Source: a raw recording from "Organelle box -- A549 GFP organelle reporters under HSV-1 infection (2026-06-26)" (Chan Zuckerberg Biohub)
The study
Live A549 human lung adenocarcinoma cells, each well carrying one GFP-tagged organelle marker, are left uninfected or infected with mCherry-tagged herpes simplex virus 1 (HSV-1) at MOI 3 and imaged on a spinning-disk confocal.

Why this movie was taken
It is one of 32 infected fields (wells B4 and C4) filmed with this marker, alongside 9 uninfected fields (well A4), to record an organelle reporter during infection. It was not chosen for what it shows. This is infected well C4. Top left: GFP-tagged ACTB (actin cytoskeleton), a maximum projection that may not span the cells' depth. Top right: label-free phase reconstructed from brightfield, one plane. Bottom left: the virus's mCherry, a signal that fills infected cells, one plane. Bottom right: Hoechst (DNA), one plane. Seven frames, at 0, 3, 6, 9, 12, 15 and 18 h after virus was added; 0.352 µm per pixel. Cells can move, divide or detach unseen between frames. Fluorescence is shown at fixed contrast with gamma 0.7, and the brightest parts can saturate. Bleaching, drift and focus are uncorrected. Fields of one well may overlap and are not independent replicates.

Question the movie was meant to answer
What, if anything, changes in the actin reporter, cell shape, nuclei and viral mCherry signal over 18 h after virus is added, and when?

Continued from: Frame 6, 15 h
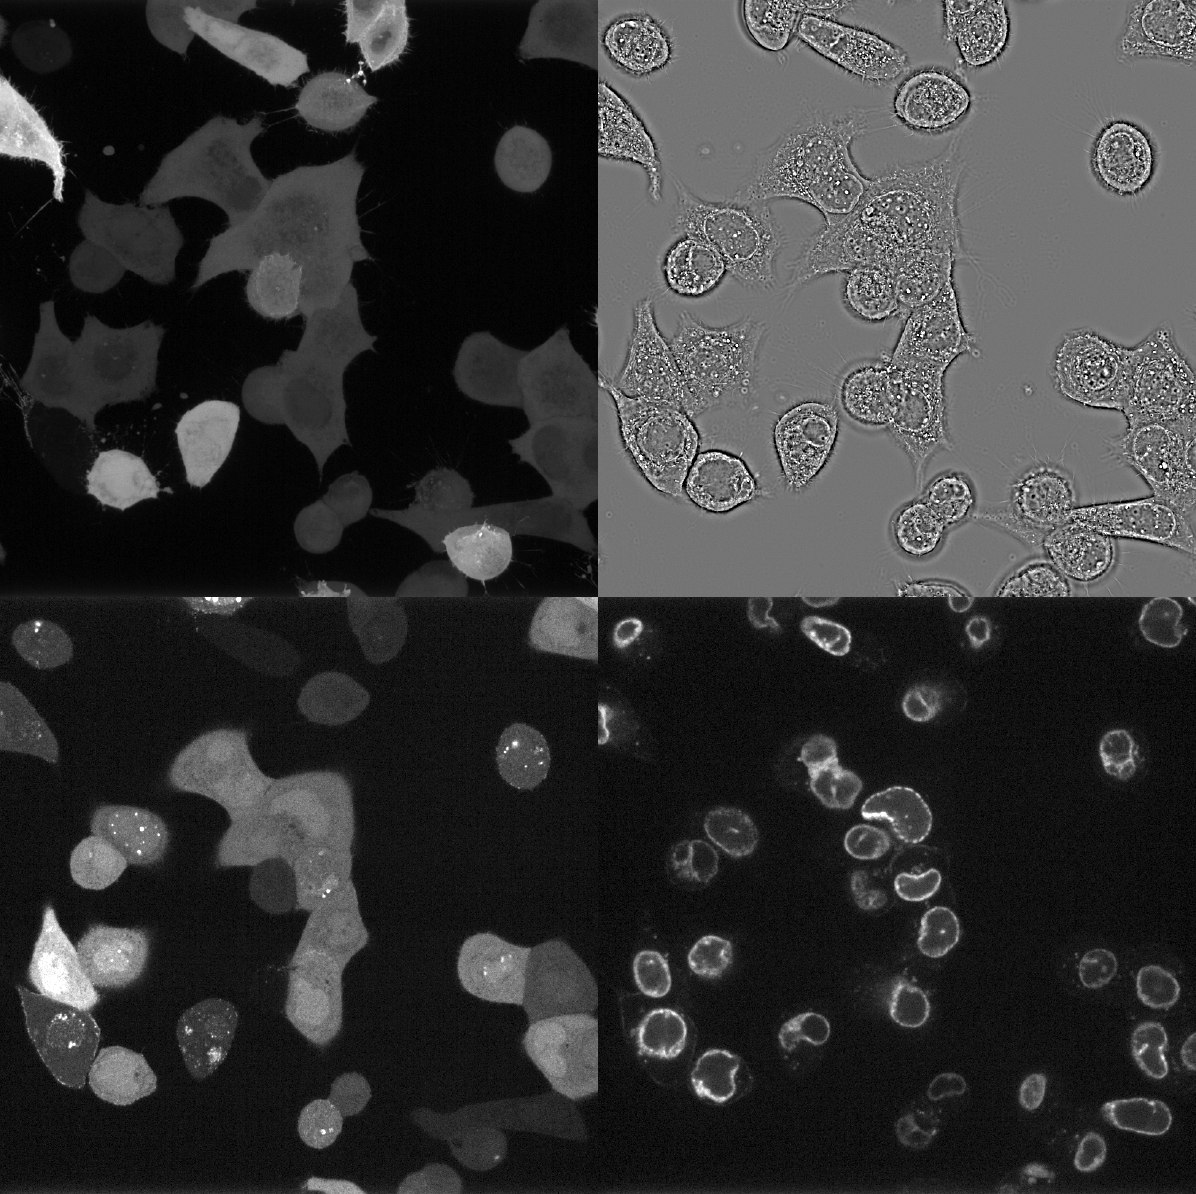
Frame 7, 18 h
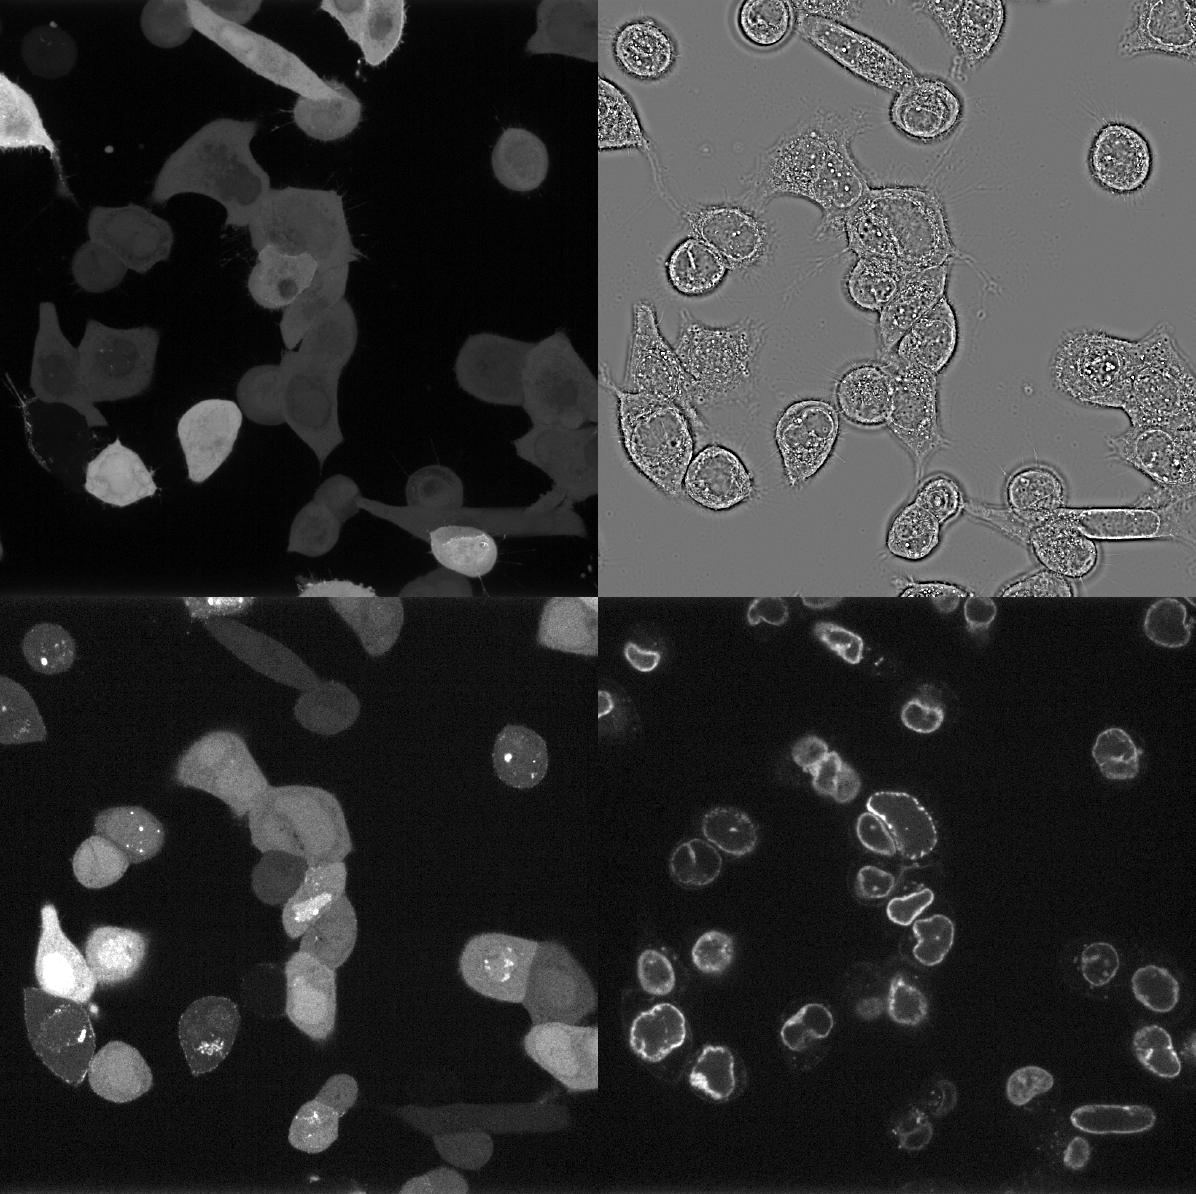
Late infection is tipping more cells back toward contraction, though none in the centre has visibly burst. The large central cell has given up the corner it had at 15 h and stands tall and compact, leaving thin retraction fibres on both sides, so its spreading was temporary. The chain cells below it have also narrowed and rounded. Actin is not shut down: the small, weakly mCherry-positive cell beside them has flattened a lamella onto its neighbours, and the upper spindle has lengthened to touch the oval cell.

In the central cell, DNA is now a thin, beaded rim around a larger interior, fitting replication compartments pushing host chromatin outward. The second nucleus that already shared its mCherry-filled outline at 12 and 15 h now presses against it, so this is no late fusion event; binucleation, earlier fusion or overlap are all possible.

mCherry specks have gathered into bright clusters in several cells. In the cell below the central one, and in the flattened cell on the right, they lie within the DNA rim, so these are nuclear, perhaps viral assemblies or aggregates rather than lysosomes. In the GFP-bright partner the cluster sits in the cytoplasm beside the nucleus, where an assembly site, aggregate or lysosomes would look similar.

Uninfected sheets are now flat and 84–91% covered, against about 34% here, so the lasting contraction goes with infection, although only one control well was filmed.

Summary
A549 cells balance actin-driven spreading and adhesion against actomyosin contraction. HSV-1 brings its DNA into the nucleus, expresses genes in a cascade and replicates there, and in other work its compartments displace host chromatin (PMC6832731). At 0 h the cells formed a loose, flat sheet with no detectable mCherry. By 3 h many had rounded, some leaving retraction fibres, while only one showed faint viral signal. About 14 of 34 nuclei lay in positive cells at 6 h, 24 of 34 at 9 h and 30 of 32 at 12 h, with uneven levels even between neighbours. From 6 h, DNA rims around dark interiors appeared and became common, probably marking replication compartments. From 9 h several cells, including positive ones, spread again and rebuilt contacts, so actin remained usable, but covered area barely recovered: about 65% of the field at 0 h, 37% at 6 h, 38% at 12–15 h and 34% at 18 h. Blebs came and went, and I saw no clear bursting and no mitotic figures. Viral signal and cell shape were only loosely linked from cell to cell.

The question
Cell shape changed first, by 3 h, and contraction was mostly complete by 6 h, with limited respreading at 9–15 h and some renewed contraction at 18 h. mCherry began in one cell at 3 h, spread clearly at 6–9 h and reached nearly all by 12 h, with later specks and clusters; the first cell levelled off from 9 h. Nuclear DNA rims were evident at 6 h and common by 9–12 h. GFP-actin showed retraction fibres, reversible blebs and new protrusions, but no uniform filament loss. Three uninfected fields did the opposite: they spread from 45–50% to 84–91% coverage, showed dividing cells, kept dark nuclei in GFP-actin and gained no viral signal. Infected fields from well B4 and elsewhere in C4 rounded on the same schedule as this one. The contraction therefore goes with infection, but all controls share one well, an inoculum effect is not excluded for the earliest rounding, and three-hour gaps blur onset times.

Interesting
1. Some cells stay speckled with weaker diffuse mCherry from 6–9 h onward (the GFP-bright partner, for example), while others fill evenly. One GFP-dim cell also has specks along its margin at 9–18 h. By 18 h several clusters lie inside the DNA rim, which does not fit lysosomes, while the partner's cluster is cytoplasmic. The patterns are clear, their meaning uncertain: particles, assembly sites or aggregates. Capsid, glycoprotein and LAMP1 staining would separate these.

2. Infected nuclei can lose GFP-actin exclusion abruptly. In a flat left-hand cell the nucleus-to-cytoplasm ratio rises from about 0.7 to 1.1 between 12 and 15 h. Two cells in well B4 that stay flat go from about 0.5 to 1.0 in one interval each, at 9–12 h and 12–15 h. The left-hand pair here stays near 0.7 despite strong mCherry, and uninfected nuclei stay near 0.6. Rounding may explain the loss in thick cells but not in these flat ones. Actin entry or a weakened nuclear barrier would fit. Confidence is moderate that it is real, low for mechanism; optical sections, a nuclear-import reporter and fractionation would test it.

3. The central cell's rimmed nucleus enlarges from roughly 210 to 320 µm² in the imaged plane from 9 to 18 h, and the flat B4 nuclei about double from 0 to 18 h. Infected Vero nuclei swell too (PMC6832731), so compartment growth is likely, though flattening or focus could contribute. The second nucleus lies inside the same mCherry-filled outline from 12 h. Confidence is moderate for size, low for fusion. Volumetric imaging with a membrane marker and a polymerase inhibitor would help.

